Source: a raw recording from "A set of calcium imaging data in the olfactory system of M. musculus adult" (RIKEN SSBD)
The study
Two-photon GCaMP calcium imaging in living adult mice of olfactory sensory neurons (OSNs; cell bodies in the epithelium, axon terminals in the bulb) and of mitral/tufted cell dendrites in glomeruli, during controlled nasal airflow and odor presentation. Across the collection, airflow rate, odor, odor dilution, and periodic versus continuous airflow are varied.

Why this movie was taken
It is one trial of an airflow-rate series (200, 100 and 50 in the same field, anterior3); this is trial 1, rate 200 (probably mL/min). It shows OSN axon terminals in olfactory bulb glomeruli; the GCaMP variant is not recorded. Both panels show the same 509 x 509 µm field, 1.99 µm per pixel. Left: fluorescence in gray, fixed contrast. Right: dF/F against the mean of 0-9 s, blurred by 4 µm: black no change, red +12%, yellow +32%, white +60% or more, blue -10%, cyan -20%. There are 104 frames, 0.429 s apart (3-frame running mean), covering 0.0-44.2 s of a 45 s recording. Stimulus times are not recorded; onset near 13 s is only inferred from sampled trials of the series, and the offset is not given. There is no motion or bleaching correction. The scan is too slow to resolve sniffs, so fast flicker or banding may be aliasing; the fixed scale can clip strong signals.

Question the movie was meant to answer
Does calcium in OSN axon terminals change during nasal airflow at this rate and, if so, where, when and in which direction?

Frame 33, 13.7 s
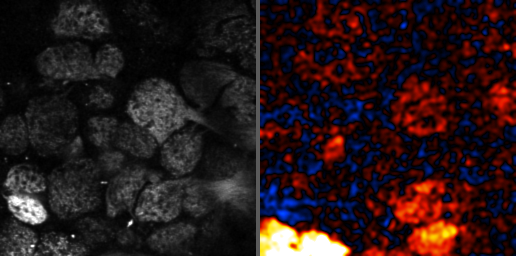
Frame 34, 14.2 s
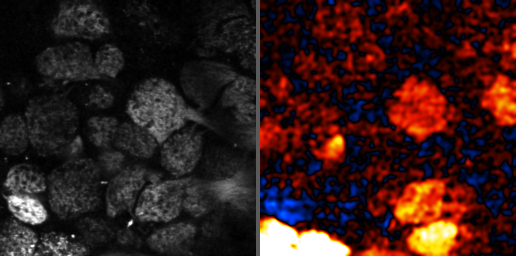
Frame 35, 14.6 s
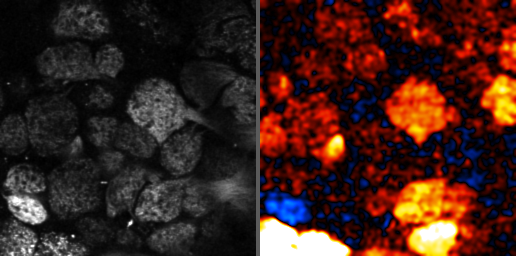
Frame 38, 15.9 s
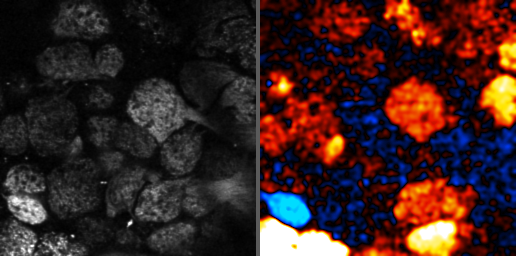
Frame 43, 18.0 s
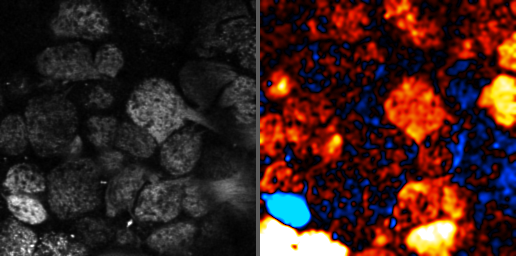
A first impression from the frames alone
One sensory axon channel loses about a third of its resting fluorescence during the stimulus, then refills. Seen: an even, sharply bounded fall passes the -20% display limit by about 16 s. Raw fluorescence reaches about -35% near 23.6 s, then recovers to rest by about 37 s. The glomerulus touching it does not fall, which argues against bleaching or defocus. Notes record the same suppression at the other two rates. Known: terminal calcium can fall through presynaptic inhibition or through reduced firing in the nose. Inference: this channel was probably tonically active, so airflow could be signalled by switching an input off as well as on. The brightness may partly be resting calcium, though high GCaMP expression is an alternative.

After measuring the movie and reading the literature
Airflow dims one bright smell-nerve glomerulus
While air flowed through a mouse's nose, the brightest resting cluster of smell-nerve endings in this field lost about 20 to 35% of its calcium-indicator glow and then recovered, in all three recordings of one field; whether the nerve cells fired less or their endings were inhibited in the brain is not known.

When air is driven through the nose, many olfactory sensory axon glomeruli in this field brighten. One does the opposite. The brightest resting glomerulus, at the left edge, dims evenly by about a third at rate 200 and returns to rest by the mid-thirties of seconds: -34.6% over 20-23.5 s in pixels that never reach the display ceiling, -3.5% at 33-36 s. It repeats in 3 of 3 movies of this field, -28.2% at rate 100 and -19.7% at rate 50. Of 53 subregions, it alone falls strongly in all three.

That much is seen. Processing of the movie is unlikely to have made it. The 3-frame running mean blurs timing by about half a second but cannot create a ten-second fall; display clipping hides part of the fall rather than making it; the dF/F baseline is flat before onset. Drift is under half a pixel, and blur predicts a brighter rim where a dimmer one is seen. Its texture changes somewhat more than its neighbours' at rate 200, but not at 100 or 50, and no z-stack exists to exclude a local tissue shift. Starting brightness is the same in all trials, against bleaching.

The cause is untested. Either the sensory neurons fire less, perhaps because flow clears an odour that was driving them, or bulb circuits inhibit their terminals. I first took the timing to favour the nose, since one excited neighbour fades at rate 50 while the suppression holds. A direct comparison does not bear this out. The corner glomerulus stays excited until airflow stops, its level ranks like the suppression, and delayed, saturating inhibition driven by the lower region fits all three movies with one gain (R2 0.966), as well as airflow with a gain per trial (0.969). The touching upper glomerulus also dips 5-9% at the lower rates, contrary to the first reader's remark. Against lateral inhibition, that same neighbour rises at rate 200, and no other subregion is suppressed throughout. I leave the two nearly even.

Depth is ordered by flow rate, but rate and trial order are confounded, so flow grading is not established. Tonic activity is inferred from the reversible loss; indicator expression may also contribute to brightness. Signalling by switching off is a hypothesis from one glomerulus in one field.

The likely source paper, Iwata et al. 2017, was not readable, so its Figure 1D may already show this. The nearest paper I opened describes airflow-dependent basal glomerular activity that permits graded decreases; another reports inhibitory odour responses in sensory glomeruli. What remains is one reproducible example during airflow: a new case of a known kind.

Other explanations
1. Presynaptic inhibition of the terminals (GABA-B or D2) driven by neighbouring excited glomeruli (about 40%). For: two strongly excited regions lie just below; LL2-driven saturating inhibition fits all three movies with one gain; late LL excitation is ranked like the suppression; the other touching glomerulus dips 5-9% at rates 100 and 50. Against: only 1 of 53 subregions is strongly suppressed in all three movies, though other regions also adjoin excited ones; the upper neighbour rises at rate 200, when excitation is greatest; a paper I opened says GABA-B reduction of OSN responses is largely intraglomerular.

2. Post-excitatory undershoot (about 3%). A second glomerulus near x 150, y 210 does this at rate 50: +2%, then -17 to -22%, still -12% at 40 s. The target shows no early rise and recovers from offset.

3. Focus or motion (about 4%). For: at rate 200 the target's registered texture correlation, 0.965, is below its neighbours' 0.990 and 0.985, though display clipping, which lifts as it dims, may contribute. Against: at rates 100 and 50 it is 0.990-0.993 and still falls; flat neighbour; wrong sign in the ring for blur.

4. Bleaching or saturation (about 1%). Against: recovery in each trial, equal starting brightness 0.764, 0.764, 0.755, larger fall in unsaturated pixels.

5. pH or blood absorption (about 7%). Untested. Blood absorption should dim neighbours too; activity-linked pH is not excluded.

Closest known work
Nearest opened: PMC13116878 (passages), glomerulus-specific basal activity map. Same: glomeruli differ in resting calcium, partly through endogenous and airflow-driven OSN firing; its discussion says such a map permits graded decreases ('Inhibited-glomeruli') as well as increases; it cites work on OSN-axon airflow responses in about 50% of glomeruli. Different: awake mice, labelled axons plus bulb neurons; plugging the nostril lowers activity; in the passages read, no single sensory glomerulus suppressed by imposed airflow.

PMC7335155 (passages): GCaMP imaging of OSN terminals; says inhibitory responses were more easily detected in glomeruli than in cell bodies. Different: odours, freely breathing mice, airflow held at 100 mL/min.

PMC9352350 (keyword passages): odour mapping of sensory input; the passages mention suppression only in bulb output.

PMC5676773 (not opened, abstract): fly odours inhibit basal OSN firing.

Inagaki et al. 2020, 'Widespread inhibition, antagonism, and synergy in mouse olfactory sensory neurons in vivo': title only, in reference lists; not readable. PMC7443284 was tried and is not in the collection.

Left as new, in readable print only: a sensory-axon glomerulus suppressed during airflow with no odour named in the record.

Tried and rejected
My own first argument, that sustained suppression while excitation collapses favours a nasal origin, is withdrawn: the field mean hid the corner region LL, which stays excited to offset, and the model fits do not separate the two. Those fits are descriptive; other single-region fits with a common gain ranged from R2 0.72 (lowR) and 0.75 (LL, strongly saturating) to 0.966 (LL2, moderately saturating), so the choice of region and saturation was searched.

Saturation: repeated on never-clipped pixels. Drift: sub-pixel registration (a failed run in a check was fixed). Translation test: shifts raised the unsaturated mean, partly by pixel selection, so weak. Blur: wrong sign in the ring. First census (20 regions) merged the target with its upper neighbour; replaced by the 53-subregion census, which over-splits. dF/F maps in a check had a constant added only to the denominator and are biased blue; replaced in a check.

